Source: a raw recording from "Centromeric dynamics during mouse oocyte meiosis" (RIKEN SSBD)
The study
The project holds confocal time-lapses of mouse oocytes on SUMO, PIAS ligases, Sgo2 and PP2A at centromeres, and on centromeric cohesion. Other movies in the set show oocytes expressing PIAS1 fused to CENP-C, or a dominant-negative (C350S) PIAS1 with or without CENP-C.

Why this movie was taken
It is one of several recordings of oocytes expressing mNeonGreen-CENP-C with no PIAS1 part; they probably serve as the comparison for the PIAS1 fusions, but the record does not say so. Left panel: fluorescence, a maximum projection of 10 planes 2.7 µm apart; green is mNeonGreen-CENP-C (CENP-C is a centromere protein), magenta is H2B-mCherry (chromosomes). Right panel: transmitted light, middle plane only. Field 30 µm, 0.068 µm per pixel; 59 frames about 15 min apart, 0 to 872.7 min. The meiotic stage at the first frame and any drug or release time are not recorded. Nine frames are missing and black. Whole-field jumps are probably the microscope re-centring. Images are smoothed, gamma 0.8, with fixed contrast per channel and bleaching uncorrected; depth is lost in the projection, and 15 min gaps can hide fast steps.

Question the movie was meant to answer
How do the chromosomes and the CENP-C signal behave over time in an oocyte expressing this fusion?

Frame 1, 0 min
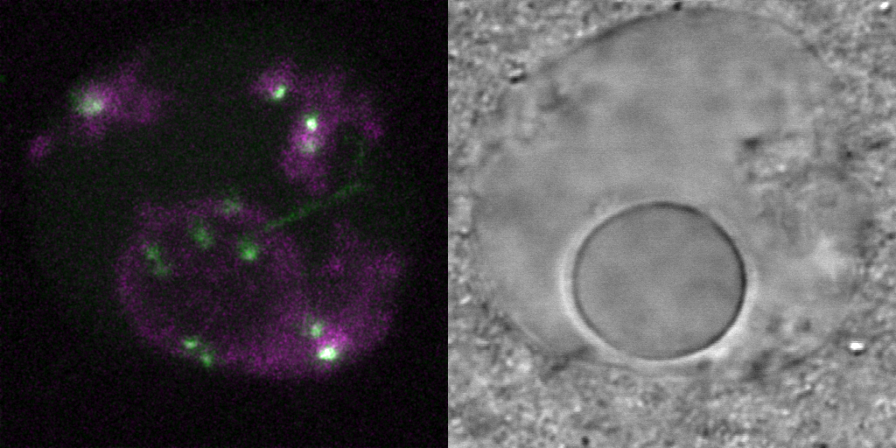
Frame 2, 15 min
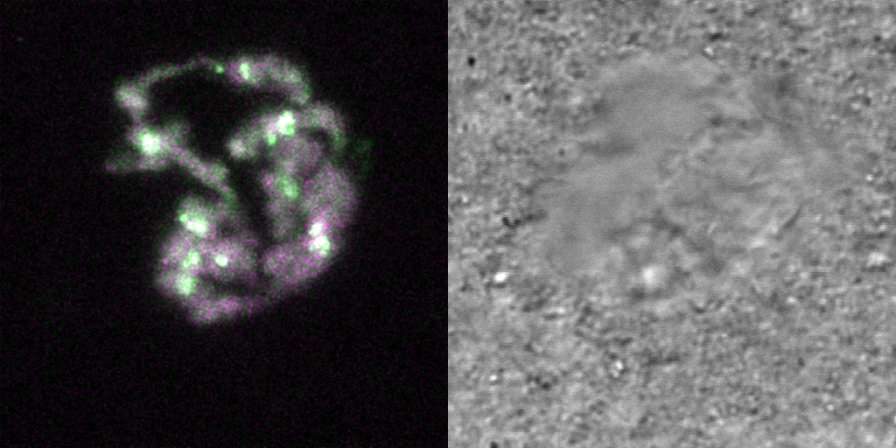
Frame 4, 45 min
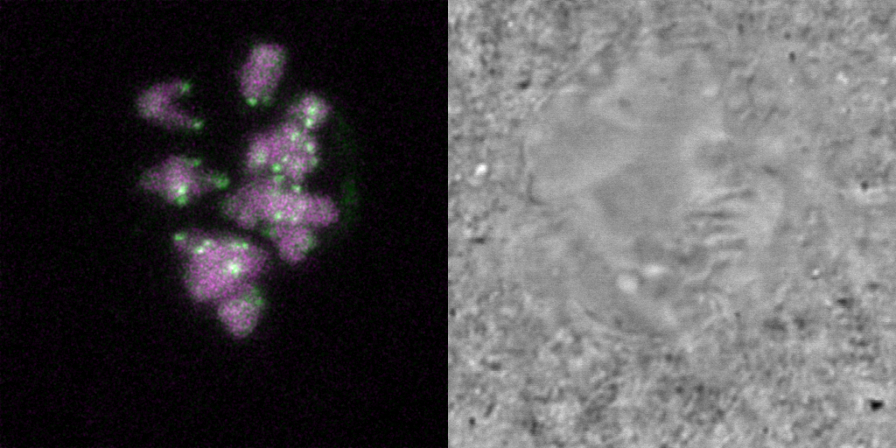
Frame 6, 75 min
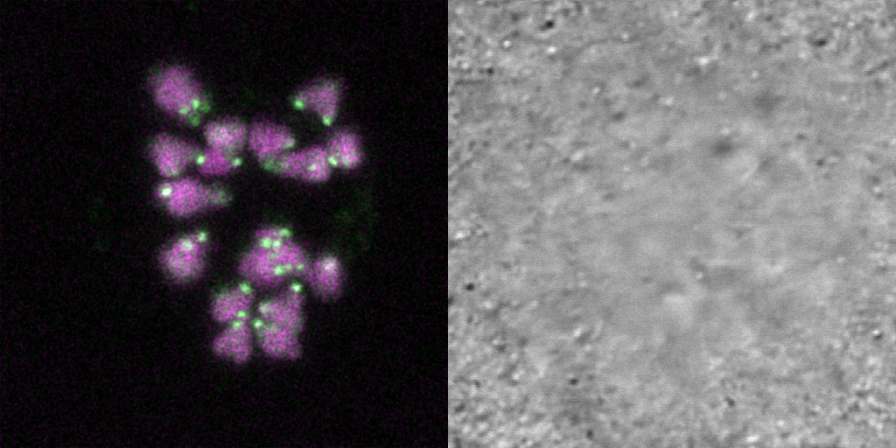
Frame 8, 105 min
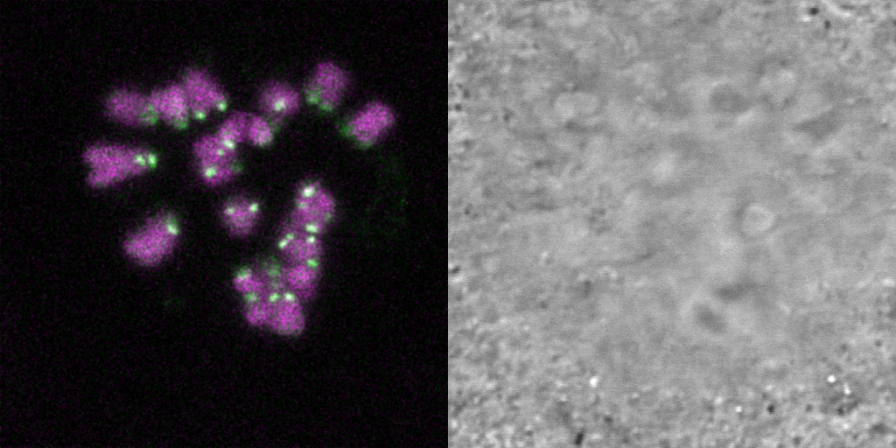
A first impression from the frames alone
CENP-C floods chromosome arms at nuclear breakdown, then is lost over two to three hours. Seen: at 0 min CENP-C is mainly focal with little on H2B patches. At 15 min it coats all chromatin, and this fades by 105-166 min while sharp centromeric foci remain. My earlier notes put the arm signal relative to H2B at about three quarters of its 15 min value at 45 min and below a third by 166 min. Known: CENP-C binds nucleosomes, and mitotic kinases can change its CENP-A binding. Inference: breakdown may switch on low-affinity binding to general nucleosomes, followed by release to the cytoplasm as the soluble pool is diluted. Bulk dilution with slow exchange is the simpler alternative to regulated removal.

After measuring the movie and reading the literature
Centromere protein briefly coats chromosomes when nucleus opens
In all three mouse egg cells where it could be watched, a glowing extra copy of the centromere protein CENP-C brightly coated whole chromosomes by the first frame after the nucleus broke down, then faded from the chromosome arms to below half, relative to DNA label, in about 90 to 135 minutes while centromere spots remained.

What is not tested comes first: no endogenous CENP-C, dose series, FRAP, kinase inhibition or total-protein measure exists here, and the source paper was unavailable. The result concerns an expressed fusion in three oocytes.

Before breakdown, CENP-C sits in bright centromere clusters and dimly through the nucleus. Arms are not empty: away from foci, green follows H2B with slopes of 0.18-0.44. In the first frame after breakdown all chromatin is brightly coated, with slopes of 0.69-0.84, in 3 of 3 oocytes. In the main movie arm signal rises 5.8-fold and H2B 2.4-fold. In L14 the figures are 2.5 and 2.2, so there compaction alone comes close by that measure, and only the slope argues for more.

The coat then fades. Main-movie arm/H2B goes 0.96, 0.73, 0.44 and 0.26 at 15, 45, 105 and 166 min, as the first reader said; it passes half after 90-135 min in the three oocytes. Main foci stay near the 40 expected with flat summed signal, so bleaching and focus do not explain it. In L14 summed focal signal does fall, partly because coat texture was counted early; top focus brightness falls 12% in L18 and L14, against a threefold or greater fall on arms.

L1 shows only the tail of the fade (black frames). PIAS1-CENP-C is coated more strongly before breakdown than after, so the rise does not extend to that fusion. PIAS1(dn) without CENP-C leaves no chromatin pattern (1 movie), though its display scale could hide a weak one.

The best account is a rise in general chromatin binding around breakdown, followed by slow release. Bound/free signal rises about 5- to 10-fold in 3 of 3. Fast exchange with dilution predicts the opposite at breakdown. Slow release with dilution, degradation, and an overexpression origin remain open. A kinase trigger is inference from chicken cells, where CDK1 aids CENP-C binding to CENP-A nucleosomes (PMC8942963).

Projection matters. A maximum over 10 planes adds free nuclear signal to chromatin and can pair green and red from different depths, so it may understate pre-breakdown slopes and exaggerate the rise. It cannot easily make arms fade while main-movie foci persist. The 15 min gap hides the order of breakdown, compaction and coating.

Nearest opened paper: PMC13679647, same type of fusion in mouse oocytes, kinetochore localisation, no arm coat in passages read; its videos may show one. What may be new is the timed coat and its slow loss.

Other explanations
1. Overexpression produces the coat (endogenous CENP-C would not do it): about 65%, compatible with the best account. All movies are expressed fusion. L1, with the weakest nucleoplasm relative to foci, also has the lowest arm/focus ratio (0.10 and below), but its breakdown time is unknown, so dose is untested.
2. Compaction of already bound protein as sole cause of the coat: about 20%. For: arms already carry some green, and L14's simple ratio barely changes. Against: main rises 5.8-fold against 2.4-fold for H2B; slopes rise in 3 of 3.
3. Dilution with fast exchange: about 10%. It predicts a fall at breakdown and rapid clearance; free PIAS1(dn) is gone in one 20 min frame (1 movie), whereas the coat takes 90-135 min to halve. Dilution with slow release is not excluded and fits the best account.
4. Degradation or slow bleaching of an exchanging pool adds to the fade: about 15%. Total protein was not measured; H2B and L14 foci also fall somewhat.
5. mNeonGreen or any nuclear protein sticks: about 5%. PIAS1(dn) slopes -0.009 to 0.004 after breakdown, but its display scale, set by a very bright nucleus, could hide a weak coat.
6. Pure display, focus or bleaching artefact: below 5%.

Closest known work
Nearest, PMC13679647 (opened, passages read): mNeonGreen-CENP-C from injected mRNA in mouse oocytes localises to kinetochores, with no segregation defect from its expression; passages read mention no arm coat. Its videos and figures were not seen and may show one. Left as new: the timing, size and slow loss of an arm coat.
PMC8942963 (opened, passages read): endogenous GFP-CENP-C in chicken DT40 cells is mobile in interphase and immobile in mitosis, depending on the CENP-A-binding motif and CDK1 site. Same idea of cell-cycle control of binding, but at centromeres.
PMC10721191 (opened, passages read): CENP-C exchanges at Drosophila oocyte centromeres in prophase; overexpressed CID (fly CENP-A) spreads over chromatin and recruits CENP-C. Different cause, not timed to breakdown.
PMC4236741 (opened, passages read): CENP-C mislocalises to chromosomes when CENP-A is overexpressed. Not transient.
Watanabe et al. 2019: cited through PMC8942963, not opened.

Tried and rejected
Rejected: loss as bleaching or focus alone (main focal sum and count flat; L14 less clean). Rejected: onset tied to start of imaging (first post-breakdown frame at 15, 30, 60 min). Rejected as bleed-through (late ratios low). Not rejected: compaction as part of the rise, especially in L14. Withdrawn: nucleoplasm emptying as proof of capture (mixing would also do it). Withdrawn: accelerating release (clear delay in 1 of 4). Tried, not claimed: better retention near centromeres (pericentric/far-arm 1.1 early to 1.2-1.6 late in main, blur from foci not excluded). Inconclusive: dose from L1. PIAS1(dn) ratios were undefined, so slopes were used. The PIAS1(dn)-CENP-C movie could not be opened (limit).

